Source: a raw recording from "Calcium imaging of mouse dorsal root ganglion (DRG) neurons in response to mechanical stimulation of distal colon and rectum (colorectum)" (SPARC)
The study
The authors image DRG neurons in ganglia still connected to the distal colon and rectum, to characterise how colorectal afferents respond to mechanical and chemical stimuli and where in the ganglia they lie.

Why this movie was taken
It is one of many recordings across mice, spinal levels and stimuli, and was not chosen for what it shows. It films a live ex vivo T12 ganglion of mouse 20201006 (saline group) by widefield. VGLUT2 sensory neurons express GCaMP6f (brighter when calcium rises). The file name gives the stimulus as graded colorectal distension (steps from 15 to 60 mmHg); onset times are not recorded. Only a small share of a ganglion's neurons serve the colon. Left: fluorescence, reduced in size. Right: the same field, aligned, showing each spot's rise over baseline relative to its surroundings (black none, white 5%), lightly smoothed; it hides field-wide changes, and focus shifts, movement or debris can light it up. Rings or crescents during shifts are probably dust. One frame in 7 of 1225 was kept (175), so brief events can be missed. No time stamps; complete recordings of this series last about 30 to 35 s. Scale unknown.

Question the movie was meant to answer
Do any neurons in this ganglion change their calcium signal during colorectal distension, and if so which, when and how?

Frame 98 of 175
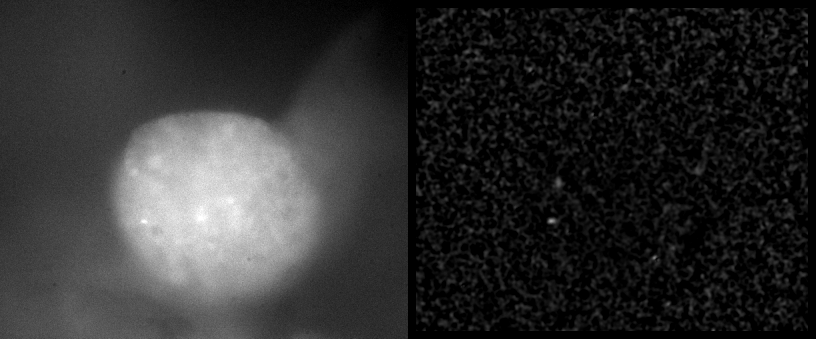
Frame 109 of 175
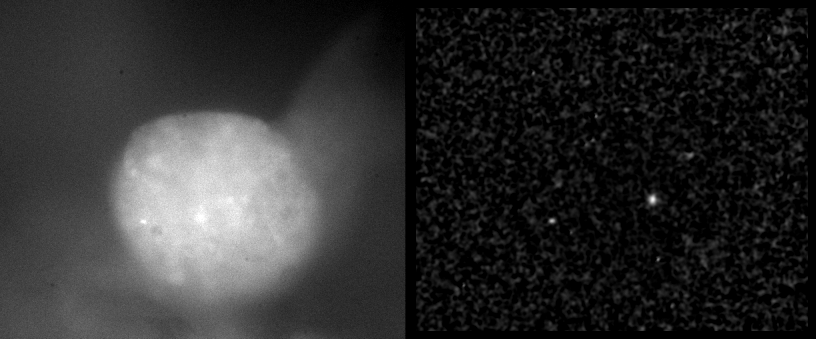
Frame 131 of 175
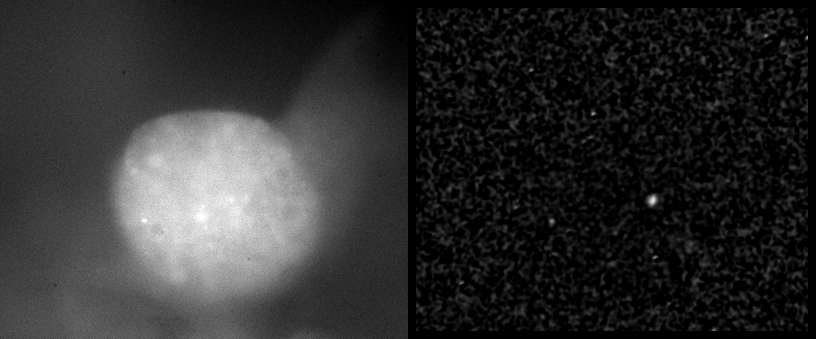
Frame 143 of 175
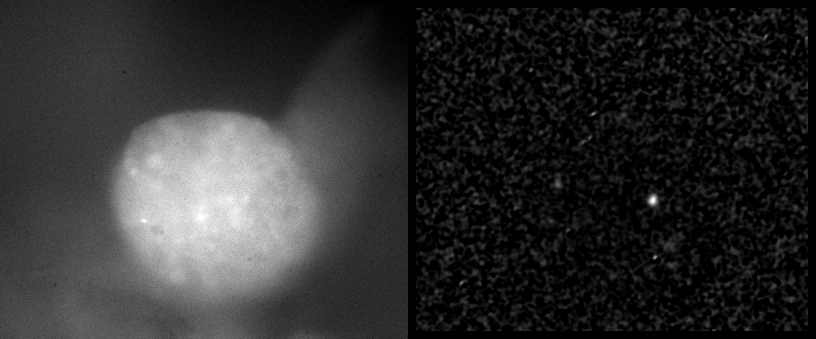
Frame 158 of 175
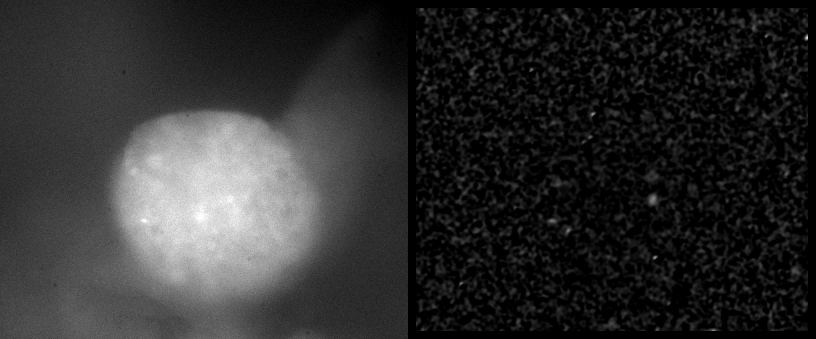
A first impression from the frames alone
One deep neuron switches from silence to a calcium plateau of roughly 10 s with two maxima. Seen: the site is at noise through frame 100, clear at 105, very strong at 115-125, weaker around 130-135, strong again at 140-145, then fading from about 150 to 160. Nearby bright somata do not follow it. Established: GCaMP6f in a soma decays within seconds, so a plateau this long needs continued calcium entry, most simply ongoing spikes. Inference: this could be a slowly adapting distension afferent. The two maxima are about 5 s apart at the estimated frame rate, so they could be two successive pressure steps. They could equally be tonic spontaneous firing. Frame 130 falls at a small tissue shift, so part of the dip may be movement.

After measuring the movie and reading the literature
One neuron's long plateau, not shown stretch-driven
One sensory neuron stayed active for roughly eleven seconds, starting close to what looks like the last gut stretch, but activity in this ganglion lined up with the stretches no more often than chance, so a stretch response is not shown.

What failed comes first. If the plateau were evidence of distension coding, active cells should tend to start with the steps. They do not, measurably: 3 of 9 onsets in this movie, 3 of 16 with the same ganglion's Lyr2, and 5 of 26 with L6 fall near an inferred step start, which chance would give (p 0.15, 0.49, 0.40). The decisive tests, a pressure log, a rest recording and repeat distension at this focus, cannot be run.

The plateau itself is real. One compact source rises by about 5.3%, against a baseline SD of 0.47% and at most 1.0% at about 400 random sites. It is silent through frame 101, peaks near 113 and stays above half until 158. Bright neighbours do not follow it. Depth is not shown. One frame in 7 was kept, so spikes and brief gaps are invisible. Spatial averaging and registration did not make the tail: 8 injected square events ended on time.

The two maxima are weak. The dip is two frames long and falls on a jump of the field. It is deeper than at 8 silent sites and at 24 of 25 static puncta, so a brief neural pause is possible but not separable from movement.

Stimulus times are inferred from tissue movement: four epochs in 4 of 4 October 2020 distension movies and none in 1 shear movie. The inference has gaps: the first epoch is faint, later gaps are not always quiet, only the main movie goes quiet afterwards, and the L1 movie differs. On this schedule the neuron ignores three steps, starts within two frames of the fourth, slightly before visible movement, and outlasts it by about six seconds. One neighbour, x281,y155, matches the fourth step closely. The second maximum follows the last step, so the first reader's idea of two successive steps is rejected.

A burst not locked to the steps is now the better reading, about 55%: a Lyr2 cell makes a similarly long plateau from mid-step, and the target's site is flat in 2 of 2 other movies, though focus differs. A response to the top step with an after-response keeps about 38%. Slow calcium clearance could lengthen either and was not tested.

The nearest paper opened, PMC7991386, defines high-threshold colorectal afferents by the same steps, and its Figure 6 caption covers such traces, unseen here. Spontaneous DRG activity seen by calcium imaging is known. What might be new is only the tail after the step, in one cell and one trial. I claim no cell class.

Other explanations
1. Response to the fourth and probably highest step, with activity outlasting it by about 29 kept frames (about 6 s): about 38%. For: onset near step 4, none at steps 1-3 (means 0.0-0.4%), and 1 step-matched neighbour. Against: all the items above; no pressure log; 1 trial. Tests needed and not possible here: pressure log, repeat distension at the same focus, rest recording, retrograde label.
2. Processing, focus or displacement: about 3%. Against: 8 square events injected into silent sites and passed through the same extraction fell to -0.08% (maximum 0.23%) after the step, so the extraction does not make the tail; fixed centroid, above random sites, no matching global or sharpness change.
3. Two pressure steps giving two maxima: under 3%. The second maximum is after the last inferred step.
4. Slow calcium clearance lengthening the tail: compatible with 1 or the main reading; not tested. The trace holds about 5.4% over 131-145 while the one step-matched neighbour returns to about 0.5%, but cells may differ.

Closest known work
Nearest: PMC7991386 (opened, most of main text): same group, preparation and 5-s steps; reports distension responders including high-threshold cells. Left as new: only a tail outlasting the step, if the response is step-evoked, which is not shown.
PMC6513768 (opened, keyword passages): same method and classes in 791 lumbosacral cells; the words afterdischarge, sustained, spontaneous, tonic and outlast found no passage. Differs: L5-S1.
PMC11017743 (opened, abstract and keyword passages): spontaneous activity in L4 DRG by GCaMP6s, silenced by lidocaine; same kind as the favoured reading. Differs: in vivo, somatic, inflamed.
PMC3791392 and PMC13254814: not opened, abstract openings only.

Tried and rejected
Step locking across cells: tested, not above chance. This lowered my estimate for a step-evoked response from 50% to 38%. The test used hand-listed active sites and inferred step times, so it is coarse. Two pressure steps for two maxima: rejected. Movement, focus, brightness or extraction as the cause of the plateau: rejected. Ramp fit with onset at 101.75: not relied on, because it also put the neighbour at 101.0 although its raw trace jumps at 104. Same neuron as Lyr2 x252,y206: rejected, about 28 px away and flat here. Automatic event counts in L6 and Lyr1: mostly follow movement, not used. Spots at x122,y70, x185,y114, x53,y283, x247,y257: same pixels across recordings, so probably dust.

